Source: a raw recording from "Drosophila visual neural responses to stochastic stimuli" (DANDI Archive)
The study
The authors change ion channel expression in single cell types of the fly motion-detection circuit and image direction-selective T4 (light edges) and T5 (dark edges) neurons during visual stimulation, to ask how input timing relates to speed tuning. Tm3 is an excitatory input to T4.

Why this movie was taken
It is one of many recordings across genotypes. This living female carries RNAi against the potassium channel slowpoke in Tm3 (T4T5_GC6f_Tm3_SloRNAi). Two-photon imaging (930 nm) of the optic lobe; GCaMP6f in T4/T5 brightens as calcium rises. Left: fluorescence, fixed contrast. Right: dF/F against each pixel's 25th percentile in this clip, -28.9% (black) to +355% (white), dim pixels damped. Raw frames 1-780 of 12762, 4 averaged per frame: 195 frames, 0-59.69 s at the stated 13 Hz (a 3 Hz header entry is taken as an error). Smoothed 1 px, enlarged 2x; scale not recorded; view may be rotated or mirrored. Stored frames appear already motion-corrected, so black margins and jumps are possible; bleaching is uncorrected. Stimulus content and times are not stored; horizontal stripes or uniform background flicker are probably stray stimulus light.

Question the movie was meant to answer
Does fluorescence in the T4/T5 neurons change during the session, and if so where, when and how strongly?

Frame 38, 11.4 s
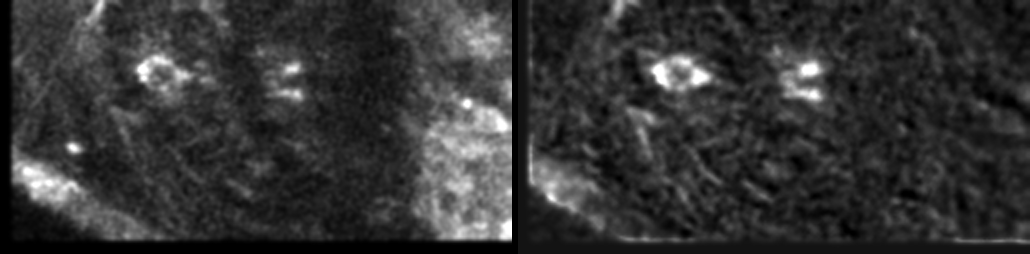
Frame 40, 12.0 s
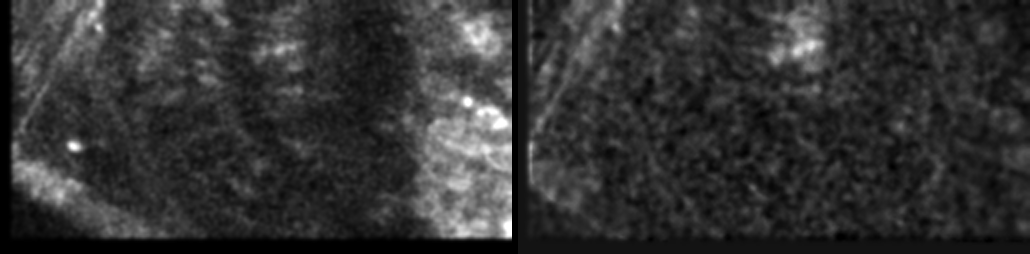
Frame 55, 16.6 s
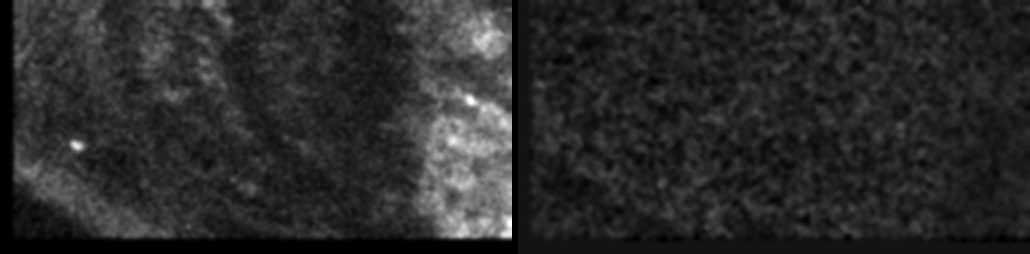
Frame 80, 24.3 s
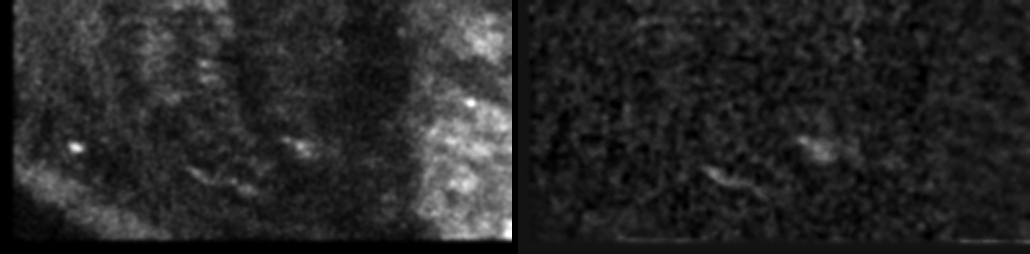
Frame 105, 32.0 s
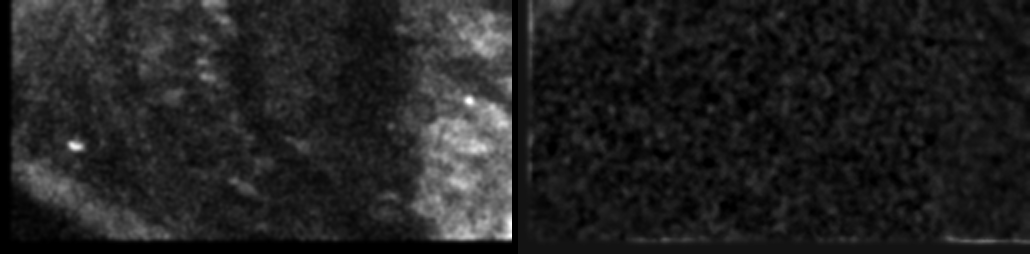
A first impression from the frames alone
A ring of terminals responds to outward light sweeps but hardly to the inward one, while its neighbour band responds to both. Seen: the ring-like group lights strongly at 11.4-11.7 s and again in almost the same place at 59.7 s, both in outward sweeps with rising stray light. In the inward light bout that region shows only weak traces near 34.2 s, although the far cluster of the other band is at its strongest. That cluster is high at 11.7, 34.2 and 59.7 s. Known: each lobula plate layer carries one preferred direction. Inference: the ring may be the more direction-selective layer, and the other band may mix layers in depth or carry opposite-direction responses. The notes say both bands respond in both directions and miss this local difference. Only one inward light sweep is in the clip.

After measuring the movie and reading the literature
Neighbouring fly motion layers prefer opposite sweep directions
In one fly, a ring of motion-sensing nerve endings brightened about three to four times more when a light edge swept one way than in the single sweep the other way, while the neighbouring band leaned the opposite way, as the known layered map of direction predicts.

T4 and T5 neurons signal the direction of moving light and dark edges and send their outputs to lobula plate layers sorted by preferred direction. The first reader saw a ring of terminals that answered two outward light sweeps but hardly the one inward sweep, while a neighbouring band answered both.

The limits come first. There is one inward light sweep, so the ring's weak response is a single trial in a single fly, and the stimulus is not stored. Stimulus times, layer markers and more inward sweeps are needed and cannot be had here.

The difference itself is real. The ring rises 165% and 134% outward and 43% inward; the neighbour's far cluster rises 139%, 182% and 256%. The weak response has the ring's own spatial pattern. Static tissue at frame 112 keeps its appearance (r 0.82; median 0.92, 5th percentile 0.80), so a large focus change is unlikely. Bleaching fails because strong bouts lie on both sides.

I then chose response sites without regard to direction. On the neighbour side 11 of 14 prefer inward light. On the ring side only 11 of 22 prefer outward and 8 prefer inward, some on thin neurite-like streaks and one strong one at the border. This corrected my first claim that the whole band shares the ring's preference. Two further bouts, when background light falls, are read as dark edges. All 14 of 14 terminal-area sites that answer both polarities keep the same direction sign. The ring's own dark response is too weak to count.

A bar at lower left and fibres at upper left respond about equally to both light directions, so the inward sweep reached the circuit. Their identity as T4 dendrites and axons is inferred.

Of five other movies, two repeat the light/dark sign agreement: 24 of 27 sites in a fly of the same genotype and 16 of 18 selective sites in an unmanipulated driver control. A third fails (17 of 28), though stripes are visible in its light map. Two were not usable. One control fly suggests that the layout does not need slowpoke RNAi; whether the RNAi changes its strength is untested.

The best reading, at about 85%, is the known layered map: the ring lies in an outward-preferring layer beside one that leans inward. Layer numbers are inferred. 'Neighbour responds to both' understates its lean, but its modest selectivity could reflect mixed depth, partly worsened by averaging and smoothing; these cannot reverse a preference.

The layer rule is in print (PMC5582866), and terminals have been mapped by calcium imaging (PMC5047565). The source paper could not be opened. Nothing is left as new beyond this instance.

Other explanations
1. The neighbour band is unselective and responds to both, as the first reader wrote: about 10%. For: one low ROI near zero, far cluster only -0.2. Against: 11 of 14 sites lean inward.
2. Single-trial variability of the ring in the only inward light sweep: about 8%. Cannot be excluded for the ring itself; the shared sign of other sites in the dark bouts argues against it for the bands.
3. Focus change in bout 3: about 3%; static strip and ring area at frame 112 stay at r 0.82, and the ring's own pattern is present.
4. Edge missed the ring's receptive field inward: about 3%; the weak ring peak falls at the expected time, and the neighbouring cluster peaks in the same frame.
5. Bleaching or stray light: under 2%; weak bout between two strong ones, background rises 41-47% in all three light sweeps.
6. Effect of Tm3 slowpoke RNAi: under 5% for the layout, which appears in 1 control fly; an effect on its strength is untested.

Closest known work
Nearest: PMC5582866 (passages opened), which states, citing Maisak 2013, that T4 and T5 project by preferred direction to four lobula plate layers (1 front-to-back, 2 back-to-front, 3 up, 4 down), T4 for light and T5 for dark. Same: adjacent layers of opposite preference, shared by both polarities. Differs: local column stimuli.
PMC5047565 (first part opened): calcium maps of T4/T5 terminals for four cardinal directions. Differs: gratings, GCaMP5, no channel manipulation.
PMC5737883 (passages opened): T4 dendrites of one subtype are strongly tuned; consistent with an untuned bar only if it mixes subtypes.
PMC5997761 (abstract only): layer-specific direction preference as known organisation.
What is left as new: nothing beyond the instance.

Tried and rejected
'The whole band shares the ring's preference' was my first wording; the site count (11 of 22) rejected it. The ring's own dark preference is not kept either. Whole-field light/dark r over wide windows was 0.47 in the main movie, 0.77 in terminals; neighbouring pixels are not independent, so site counts are preferred. The b1/b3 and b5/b3 light indices agree in sign at 31 of 34 main sites, but share the same b3, so this is not independent; in rec_15983146 only 23 of 36 agree, with bout 5 truncated. Focus, bleaching and stray light were checked (see rivals). A script crashed before rec_15982290; that movie has 12 of 195 averaged frames shifted over 8 px and was left out.
Processing: averaging 4 raw frames and smoothing blunt brief peaks and merge nearby terminals, which could create apparent mixing but not a reversal of preference; display clipping compresses the brightest responses; truncation understates the second outward sweep; the site peak is a maximum and biased upward in weak bouts.

